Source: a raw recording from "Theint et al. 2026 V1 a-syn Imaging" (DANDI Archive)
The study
Thy1-jRGECO1a mice were injected in primary visual cortex (V1) with alpha-synuclein pre-formed fibrils, which seed aggregates, or a control solution, then imaged awake through a cranial window over the following months, as a model related to Lewy body dementia.

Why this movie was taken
It is one of many recordings, collected to compare spontaneous and visually evoked activity. This awake, head-fixed mouse faced a black screen 5 months after injection; the file does not say which injection it received. Two-photon imaging of upper-layer V1 shows jRGECO1a, a red calcium indicator that brightens in neurons and their processes when they fire; it does not report aggregates. Left: fluorescence. Right: same field, rise above each pixel's 30th percentile in this clip, 0% (black) to +60% (white); faint flickering grain is photon noise. Pixels are 1.1 µm. The clip is a 59.6 s excerpt (raw frames 2006-2605 of 3000, recorded at 10 Hz), four averaged per frame, so 0.4 s apart; fast events are blurred. Frames were rigidly aligned; motion in depth remains, and bleaching is uncorrected. No stimulus times are given.

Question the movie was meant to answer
Without a patterned visual stimulus, which cells or processes in this field change in fluorescence, when, how often, and are any changes shared across the field?

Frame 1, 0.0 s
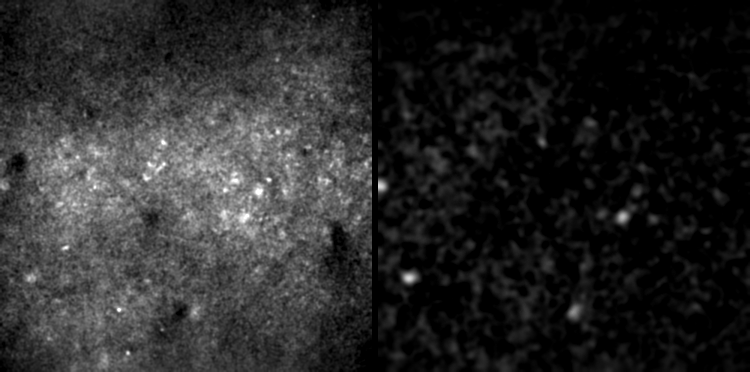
This is the upper-layer circuit of primary visual cortex in an awake mouse. Its excitatory pyramidal neurons carry jRGECO1a under the Thy1 promoter, and their dendrites and axons, together with those of neighbours, form the hazy neuropil between the brighter spots. Dark gaps are probably blood vessels, which lack the indicator. When a neuron spikes, voltage-gated channels admit calcium, which binds the sensor and brightens it. In Thy1-jRGECO1a mice the signal then halves in about 0.11-0.18 s (PMC6181368), so each 0.4 s frame reports roughly the firing within it, and a signal lasting several frames implies continued firing or a large calcium load. With only a black screen, activity should come mainly from recurrent cortical input and perhaps from arousal and movement; in complete darkness about 28% of V1 excitatory neurons still responded to locomotion (PMC5030095). The recording asks whether cells fire alone or together; alpha-synuclein seeding could alter that balance, but this animal's injection is unknown.

At the start, activity is sparse. A few compact, roughly soma-sized sources stand well above their own baselines: one at the field edge, one in the lower field, one beside a vessel, and one just below the central cluster, with weaker neighbours. Many spots bright in raw fluorescence show no rise. Some are probably lysosomes, where jRGECO1a accumulates as bright, unresponsive puncta (PMC4846379); others may be cells with much indicator. The neuropil is near baseline, with no strong field-wide event.

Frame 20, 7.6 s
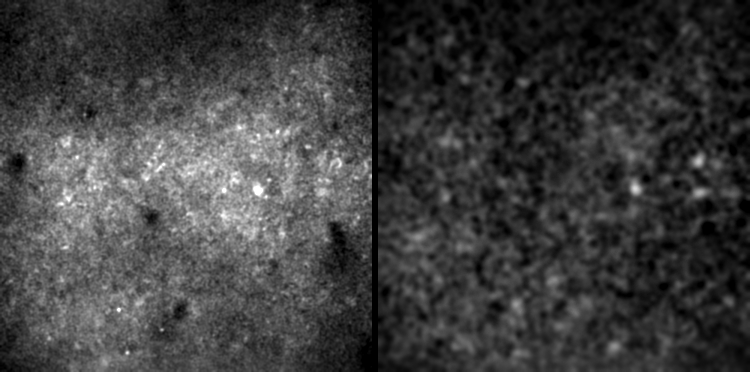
Individual neurons fire briefly and mostly in turn, then the whole field brightens. The four cells active at the start have fallen back by 1.2 s, consistent with short bursts followed by calcium clearance. Different cells then take over: a strong one in the upper field and a weaker one at the lower edge at 1.2 s, then one near the large vessel at 2.4 s. The vessel-side cell active at the start returns at 3.2 s and again from 4.4 to 5.6 s, so it is repeatedly active.

Around 4.0 s nearly everything is quiet, but at 7.6 s the neuropil jumps by about 10% within one frame while three compact sources light up. One coincides with a spot that was already bright in raw fluorescence without a rise, so high resting brightness does not mean a silent cell. The shared rise probably reflects synchronous input to many dendrites and axons, possibly from arousal or movement. Fine bright puncta keep their contrast while the haze around them brightens, so the signal is added to the neuropil, as calcium would do, rather than coming from a change of focus or illumination.

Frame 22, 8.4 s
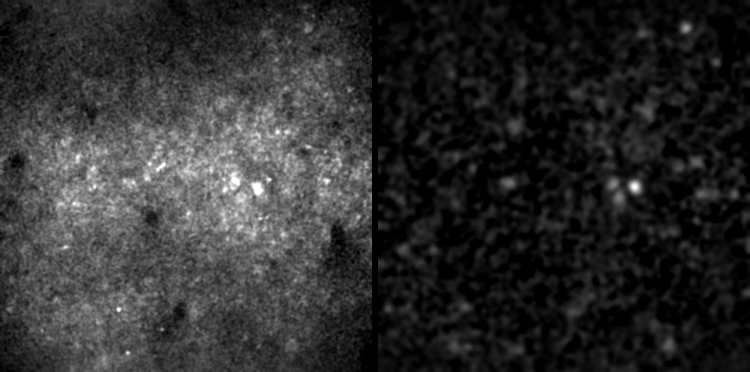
The shared rise in the neuropil is brief, while a few neurons outlast it. The diffuse signal drops by 8.0 s and is near baseline at 8.4 s, and the pair of sources toward the field edge fades with it. The bright cell in the central cluster instead climbs and stays high, so it probably kept firing, and by 8.4 s two close neighbours have joined it. They could be cells sharing local input, or processes of one neuron; these frames cannot tell.

Other sources come up at 8.0 s as the neuropil falls: one left of the cluster and one in the upper field are still raised at 8.4 s, while several in the lower field have mostly faded. This staggered recruitment is hard to explain by a uniform brightness change. The neuropil's fall fits calcium clearance after a short volley of input, since this sensor loses most of its signal within one 0.4 s frame. Fine bright puncta stay equally sharp, so tissue motion in depth probably adds little.

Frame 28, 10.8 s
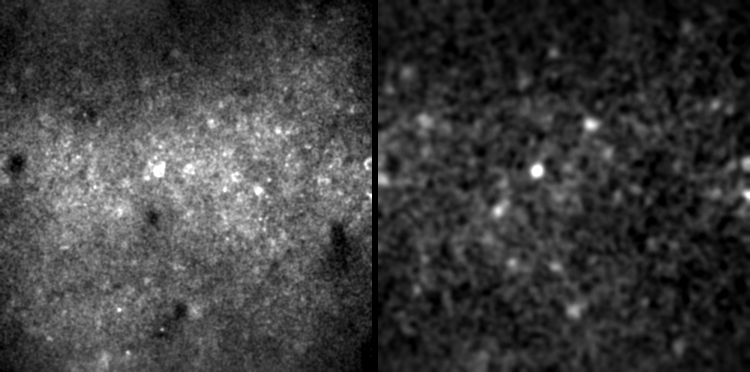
The circuit falls nearly silent, then many sources rise together. The central-cluster cell decays over about a second, leaving a faint residue at 9.2 s; this is slower than the sensor's own clearance, so its firing probably tapered off rather than stopping at once. Around 9.2 s almost the whole field sits below baseline, probably a shared lull in input. Isolated activity follows: the source left of the cluster, raised at 8.4 s, returns at 9.6 s. At 10.0 s the neuropil makes a first, weak shared rise of about 6%, with another source above and left of the lower vessel appearing in that frame only.

After a quieter frame at 10.4 s, the neuropil rises by about 10% at 10.8 s together with a very strong central source and several others, including two at the field edge. This is the second strong pairing, which supports shared drive, perhaps arousal or movement. Ring-shaped cell bodies become clearer in raw fluorescence at the same moment. jRGECO1a carries a nuclear export signal (PMC6181368), so a neuron that loads with calcium brightens as a ring of cytoplasm, and these rings probably mark recruited cells rather than a new focal plane.

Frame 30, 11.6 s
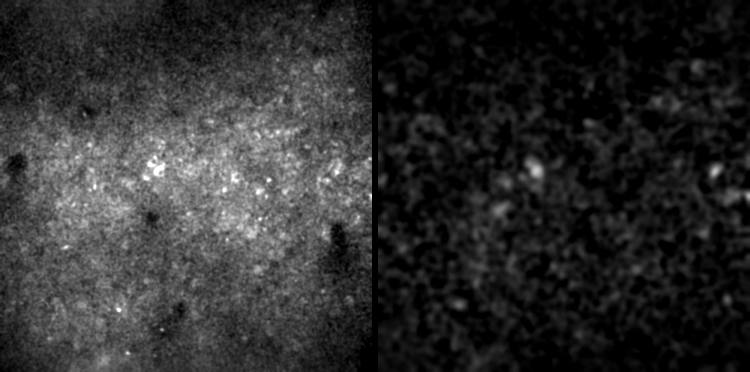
The second shared rise ends as quickly as the first. The neuropil halves by 11.2 s and is close to baseline in the upper field by 11.6 s, and the vessel-side source active at 10.8 s is gone by 11.2 s. The upper source fades more gradually over both steps, as do the two at the field edge; because the sensor itself clears faster, these cells probably kept firing at a falling rate.

The central cell dims but stays raised, and by 11.2 s an immediate neighbour has joined it; the pair persists at 11.6 s, echoing the late recruitment at 8.4 s. The source below and left of it also outlasts the volley. A few sources are staggered: one beside the upper source peaks at 11.2 s only, and one near the large vessel builds at 11.2 s and is stronger at 11.6 s.

Local firing therefore probably outlives the shared input. The abrupt losses need no movement of the tissue: they are what fast calcium clearance should produce, and fine puncta around these cells do not change.

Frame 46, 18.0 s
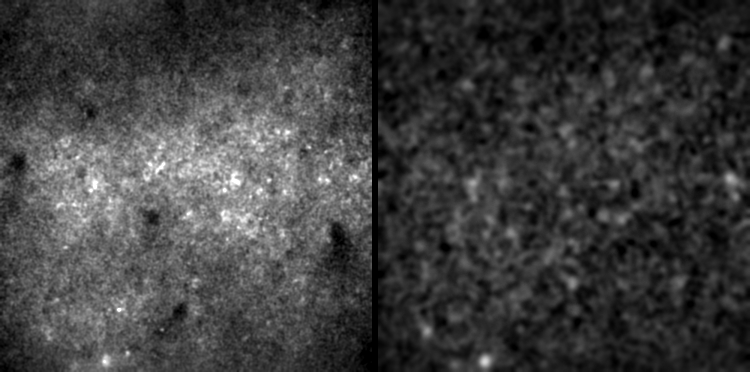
The circuit keeps a modest diffuse signal while individual neurons fire strongly in turn, so the strength of the shared input and of local firing need not match. The central cell fires a second burst at 12.0-12.4 s, together with scattered sources in the lower and right field, while the neuropil is raised by only 4-6%; it has nearly decayed by 12.8 s, as one upper-field source and two small lower-field sources rise. After a lull at 13.6-14.0 s, two sources left of the cluster fire at 14.4-14.8 s. A neuron above the lower vessel then saturates the scale from 14.8 to 15.6 s, as the neuropil climbs to about 7% at 15.6 s. By 16.0 s it has faded and its weak neighbour nearer the vessel is brighter, suggesting staggered firing of two cells or processes.

The field then sinks to a shared low at 16.8 s and recovers weakly at 17.2 s. At 18.0 s the neuropil rises by about 10%, but only a few sources stand out, the strongest at the lower edge. This probably reflects widespread subthreshold or axonal input that has so far driven few local cells strongly.

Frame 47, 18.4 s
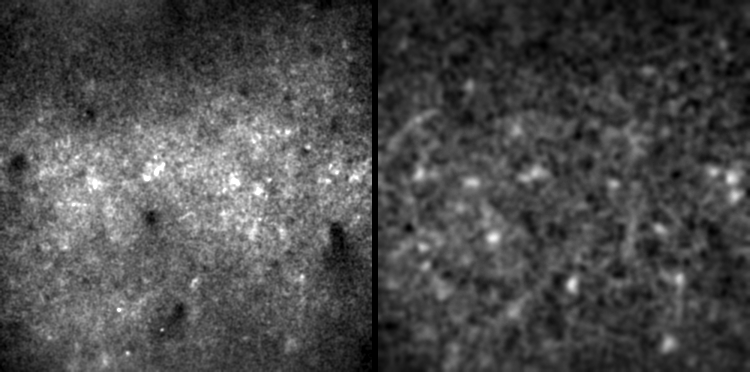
Many neurons or their processes now join the shared rise, which grows into the strongest so far: the neuropil reaches about 15% above baseline, and compact sources follow its onset within one 0.4 s frame. The sources brighten left of the central cluster, above and left of the lower vessel, and at the field edge, where a weak source becomes a tight group.

Elongated processes also stand out: a curved one on the left, a straight one right of the cluster, and thin ones running from two compact sources in the lower field. These are probably dendrites or axons filling with calcium during a common volley, perhaps driven by arousal or movement.

The strongest source at 18.0 s, at the lower edge, loses about half its signal in this one step. That fits a neuron that fired at the onset and then slowed or stopped, since calcium leaves this sensor within a few tenths of a second. Raw cell outlines look sharper because active cytoplasm brightens around dim nuclei, while fine puncta keep the same contrast, so the newcomers more probably fired than entered focus.

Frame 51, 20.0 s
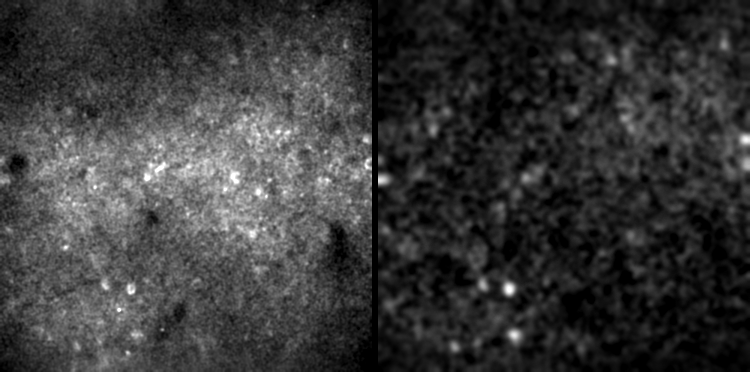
The circuit holds its strongest shared rise for well over a second, and a neuron above and left of the lower vessel fires its burst within it. The neuropil stays 11-14% above baseline from 18.4 to 19.6 s, with a slight dip at 19.2 s, and at 20.0 s is still about half raised, most in the upper field. The neuron appears abruptly at 19.2 s, saturates the scale at 19.6 s and remains bright at 20.0 s, which implies firing over at least three frames.

Its raw profile goes from a filled disc at the peak to a ring at 20.0 s, the shape of cytoplasmic indicator around a dim nucleus, so the ring simply becomes visible as the glare subsides. A fine bright punctum less than 30 µm away stays equally sharp throughout, so focus has not moved appreciably. A ring-shaped neighbour and a source below join it, probably a small local group recruited late.

Elsewhere sources turn over: two strong at 18.8 s have lost about half or more by 19.2 s, and others at the field edges persist from 19.2-19.6 s. The elongated processes of 18.4 s are mostly gone by 18.8 s, which fast clearance of calcium from thin processes can explain.

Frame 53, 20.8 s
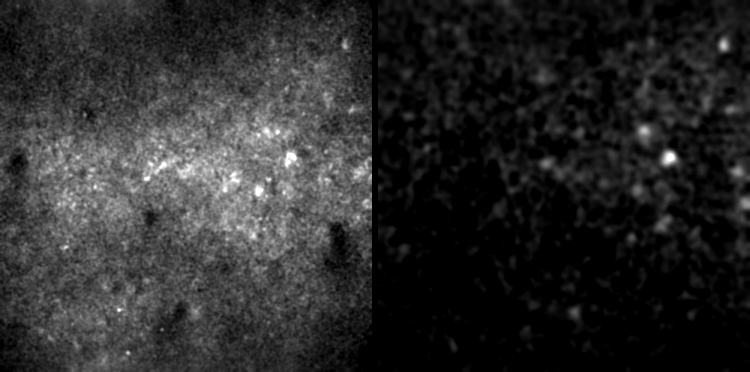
The long shared rise now withdraws from the lower field first. Lower-left neuropil, about 18% above baseline at 19.6 s, is down to roughly 3% at 20.4 s and below baseline at 20.8 s, while the upper field still holds about 10% at 20.4 s and 6% at 20.8 s. The shared signal is therefore not uniform; input to dendrites and axons probably ended sooner in one part of the field.

The neuron above and left of the lower vessel drops from scale-saturating at 20.0 s to a faint ring-shaped trace at 20.4 s, and its neighbour and the source below go with it. Such a fall within 0.4 s is expected once firing stops, because the sensor loses most of its signal in that time, and a nearby fine punctum does not dim. The local group therefore probably fell silent together as its shared input ended.

Above the large vessel one compact, soma-sized source appears strongly within a single frame at 20.8 s, beside a weaker one already active at 20.4 s, and a source near the upper edge brightens from a faint signal. These neurons fire as the shared rise is ending.

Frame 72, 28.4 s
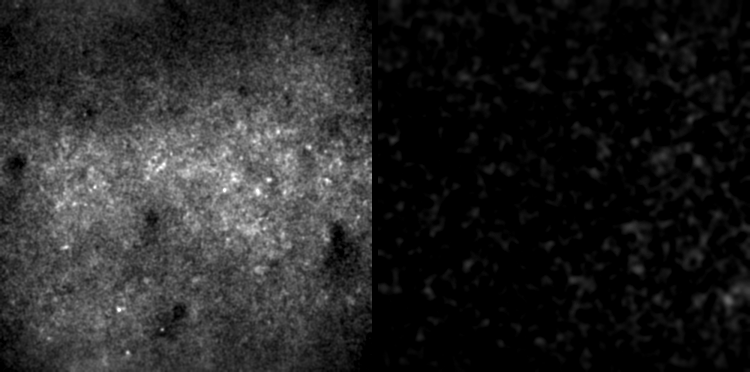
The circuit alternates between weak shared input and sparse local firing, then goes almost silent. The sources of 20.8 s leave only residues at 21.2 s and are gone by 22.0 s, when the whole field is quiet. At 23.2 s the neuropil rises weakly and broadly, by about 6%, with only a few compact sources, and is back near 2% by 24.4 s. A second, smaller rise at 24.8 s coincides with a pair of sources in the lower field and a ring-shaped soma in raw fluorescence. This resembles low-level synaptic or axonal input that recruits few cells strongly.

By 26.0 s the neuropil is near baseline, yet the source beside the lower vessel is active from 25.6 s, at the same place as the cell that fired repeatedly in the first seconds, and another fires near the large vessel until 26.8 s. A different, scattered set is up at 27.2 s, strongest in the lower field and toward the edge, so neurons can be active without a field-wide rise. At 28.4 s only faint residues remain.

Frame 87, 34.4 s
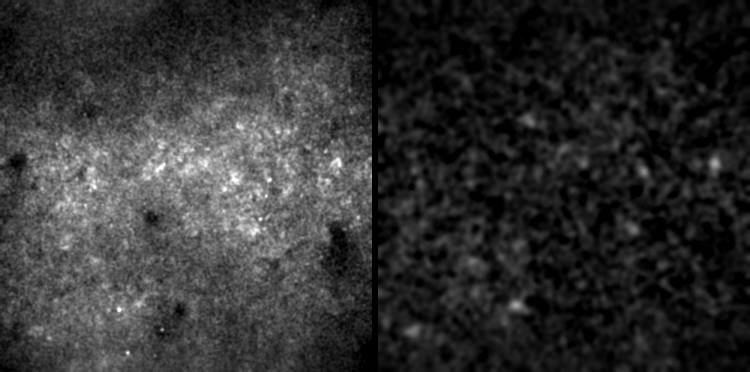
Individual neurons fire strongly with little shared input, the clearest separation so far between single-cell and field-wide activity. The neuropil rises weakly, by about 4%, from 30.4 to 31.2 s. An upper-field neuron is active at 30.4 s, back near baseline at 30.8 s, and saturates the scale at 31.2 s as a broader neighbour brightens. It therefore probably fires two separate short bursts, which the fast sensor resolves. The neuron above and left of the lower vessel is active in between, at 30.8 s.

By 32.4 s the upper neuron is dark and most of the field is at baseline, apart from a source above the central cluster and a few faint ones. From 33.2 s one neuron above the large vessel fires, saturating the scale alone at 33.6 s and still at 34.0 s before leaving a dimmer residue at 34.4 s. Sustained firing followed by calcium clearance explains this well.

At 34.4 s the neuropil is raised by about 5% with scattered modest sources, including one left of the lower vessel, at the place where one of the pair fired at 24.8 s. Weak shared input therefore does not reliably predict which cells fire strongly.

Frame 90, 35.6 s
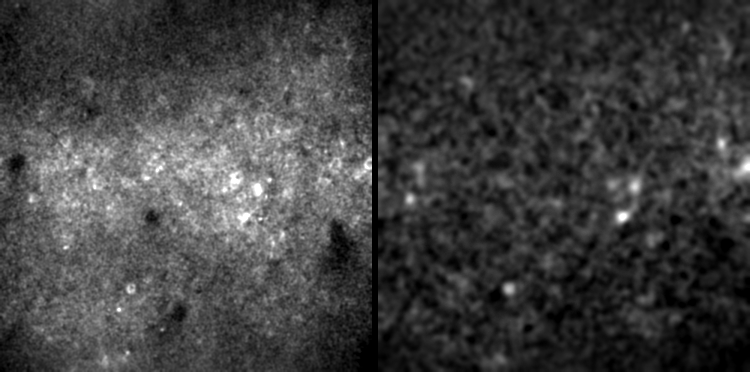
The circuit drops into a shared low, then swings within a second into another shared rise that takes in several neurons. At 34.8 s almost the whole field is near baseline and the sources of 34.4 s have faded. The neuropil partly recovers at 35.2 s, most in the right and lower field, and by 35.6 s it is broadly raised by about 10%, with strong sources in the central cluster, at both side edges and above the lower vessel. Common input, perhaps from arousal or movement, could produce this pattern.

In the cluster, a thin curved process joins the two strongest sources and continues faintly beyond one, so they may be linked parts of one neuron, probably including a dendrite, though a process merely passing by is possible.

The lower ring-shaped soma is faintly visible at 34.8 s, lost at 35.2 s and sharp at 35.6 s, while a fine punctum close to it stays unchanged. It is a neuron with sensor excluded from its nucleus, so it probably fires weakly, pauses, and fires again with the shared rise.

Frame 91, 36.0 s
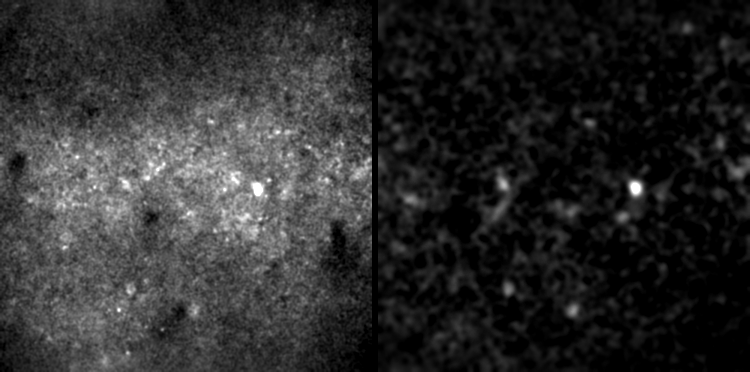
One neuron in the central cluster reaches its strongest signal just as the shared rise collapses, the same sequence seen after the first volley. The neuropil falls to near baseline within this single step and the field-edge sources shrink to faint residues, yet this compact cell saturates the scale and brightens in place in raw fluorescence. That fits a burst that continues after the common input ended.

Its partner below does the opposite, dropping from saturating to less than half, and the curved process between them disappears. Different time courses suggest two separate cells rather than linked parts of one neuron, with the process perhaps a dendrite or axon active only during the volley.

On the left, a compact source appears with an elongated process beside it, perhaps a soma and dendrite, and the repeatedly active cell beside the lower vessel is raised too. The lower ring-shaped soma dims as its calcium clears. Fine puncta keep their contrast across this step, so the exchanges more probably reflect neurons starting and stopping than a movement of the focal plane.

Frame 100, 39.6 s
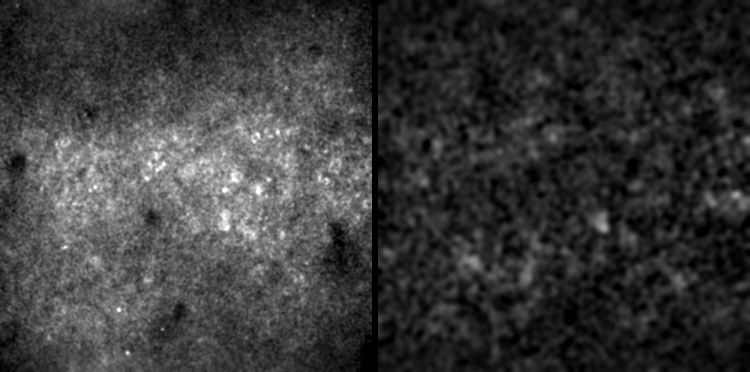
The central-cluster neuron's burst ends and the whole circuit sinks into its deepest lull yet, then the neuropil rises again with little strong somatic firing. The neuron is still near saturation at 36.4 s, then dims through 36.8 and 37.2 s to almost nothing at 37.6 s; this decline is slower than the sensor's clearance, so firing probably tailed off. The source on the left also peaks at 36.4 s. A cell or process at the field edge saturates the scale at both 36.4 and 36.8 s and is nearly gone at 37.2 s, at the same place as an edge source of 19.6-20.0 s.

At 37.6 s every part of the field falls to about 8% below baseline for a single frame, probably a brief shared pause in input. At 38.4 s a neuron near the upper-left vessel is active while the neuropil is still low. By 39.2 s the neuropil is broadly raised with only faint compact sources. Fine landmarks look the same from 37.2 to 39.2 s and do not brighten with the haze, which favours genuine shared synaptic or axonal input over a uniform brightness change.

At 39.6 s the rise reaches about 8% and modest sources join below the cluster and at the field edge.

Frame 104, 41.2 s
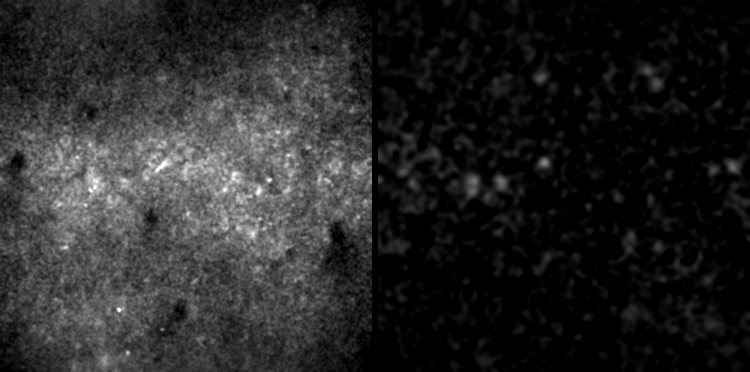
A local group of neurons left of the central cluster fires as a brief shared rise passes, and its strongest member outlasts the rise. The neuropil halves at 40.0 s and the source below the cluster disappears within that frame, as fast clearance allows. By 40.4 s the neuropil has recovered to about 8%, so this rise is double-peaked, and several neighbouring sources light up in the left group, along with one in the upper field. The strongest brightens in place in raw fluorescence, stays high at 40.8 s as the neuropil falls, and leaves a dim residue at 41.2 s. The upper-field source follows a similar but shorter course. Both fit bursts followed by calcium clearance.

Two of the group's members vanish by 40.8 s while two others appear next to the strongest cell, so neighbours probably take turns rather than fire as one unit. At 41.2 s most of the field is at or below baseline, yet weak sources remain beside the group and in the centre, a little local firing after the shared input has ended.

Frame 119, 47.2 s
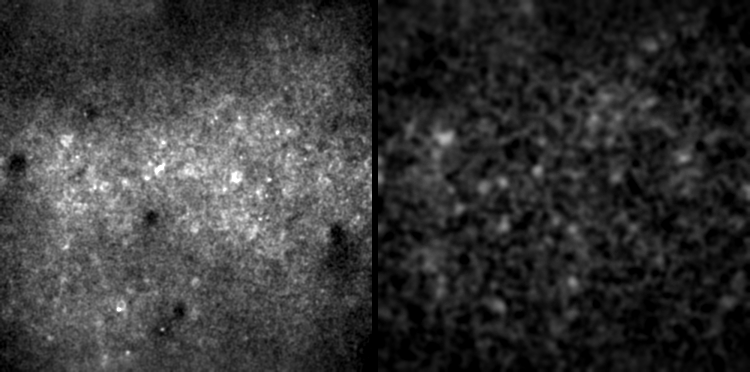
The circuit runs through two weak shared rises with a lull between them, and individual neurons fire mostly during the lull. The neuropil rises diffusely at 42.4 s with few strong sources, chiefly one with a short process at the upper field edge. At 43.6 s, with the neuropil low except in the lower left, five separate sources fire at once: two above and left of the lower vessel, one left of the cluster, one within it and one below it. At 44.0 s the central cell, a source below it and the vessel-side cell are active, the last until 44.8 s; different cells at both edges follow at 45.2 s.

From 46.4 s, with the neuropil still low, the neuron beside the left group fires strongly. It was also active at 41.2 and 43.6 s; it peaks at 46.8 s, and its dimmer residue at 47.2 s fits calcium clearance after a burst. The vessel-side cell returns at 46.4 s, one more of its many episodes.

At 47.2 s the neuropil rises by about 7% with scattered modest sources, strongest in the left field, probably another shared volley that drives few cells hard.

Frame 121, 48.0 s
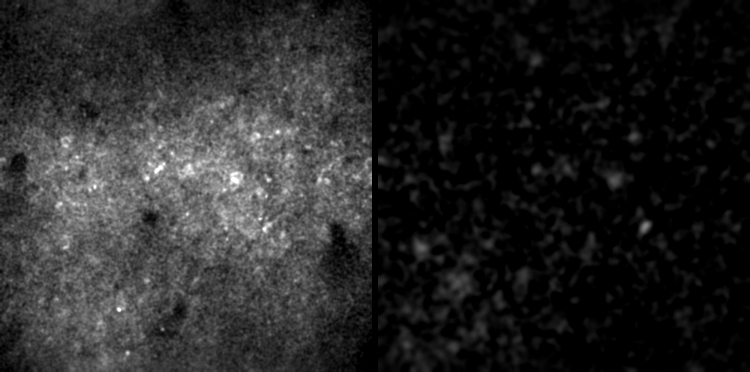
The second weak shared rise collapses within one 0.4 s step, leaving the circuit in another lull. The neuropil is still raised at 47.6 s, but by 48.0 s most of the field is at or below baseline. The exception is a diffuse patch in the lower left, which brightened to about 11% at 47.6 s and stays slightly raised, perhaps local input to its dendrites and axons.

Individual sources turn over meanwhile. The strong left-field source of 47.2 s is already weak at 47.6 s, while a spot left of the central cluster, already moderately raised, peaks then and dims to a trace by 48.0 s, as a brief burst followed by clearance would. A source below the cluster appears at 47.6 s and outlasts the rise.

A thin straight process in the upper field shows only at 47.6 s, probably a dendrite or axon active during the volley. A drop of the whole neuropil in one frame is what this fast sensor should show when shared input stops, so no movement of the tissue is needed to explain it.

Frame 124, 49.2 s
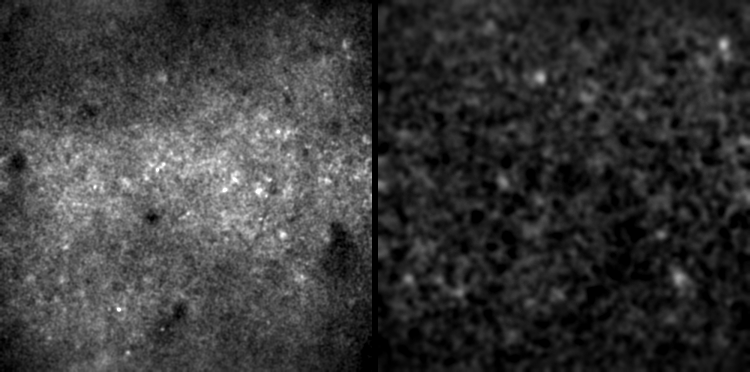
The circuit reaches the bottom of its lull and then receives another shared rise, which appears on the left before the rest of the field. At 48.4 s almost all neuropil is below baseline, including most of the lower-left patch, and the source below the cluster is reduced to a faint trace. By 48.8 s only the left neuropil has recovered, by 4-6%, while the right half stays at baseline, with two compact sources active. One of these is still raised at 49.2 s; because the sensor clears so quickly, it probably kept firing.

At 49.2 s the rise is broad and strongest in the upper field, and three soma-sized sources brighten in raw fluorescence too: one in the upper field, one near the upper edge and one below the large vessel. This may be common input reaching dendrites and axons slightly earlier on the left, though a single 0.4 s lag cannot establish spread. Fine landmarks keep nearly the same contrast on both sides, which favours real input over a tilting focal plane.

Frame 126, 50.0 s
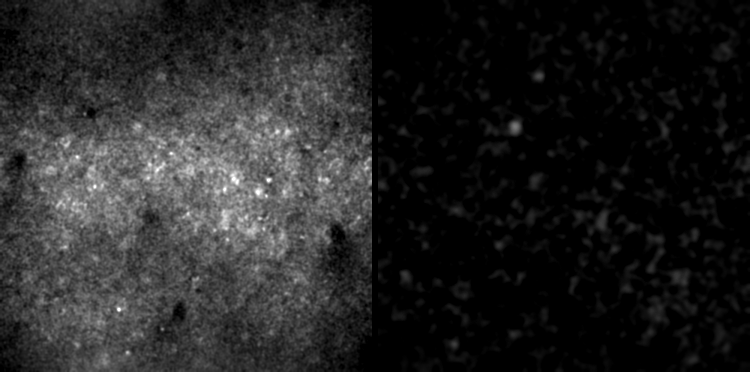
The shared rise lasts one more step, then collapses, while one upper-field neuron follows a more cell-like course. At 49.6 s the neuropil is raised almost evenly, by 8-11%, without the earlier left-sided lead. The upper-field neuron peaks as its compact soma brightens in place in raw fluorescence, then leaves a dim residue at 50.0 s. That sequence fits a short burst during common input, followed by calcium clearance. The source near the upper edge is already weaker at 49.6 s, the one below the large vessel holds, and one at the left field edge climbs from a faint signal to its peak. Members of the circuit thus peak at different moments within the same shared rise.

By 50.0 s the neuropil is at or below baseline everywhere, yet a modest soma-sized source stands out between the upper-field neuron and the central cluster. It may be firing as the volley ends. A collapse from about 9% to baseline in 0.4 s fits the sensor's fast clearance after shared input stops.

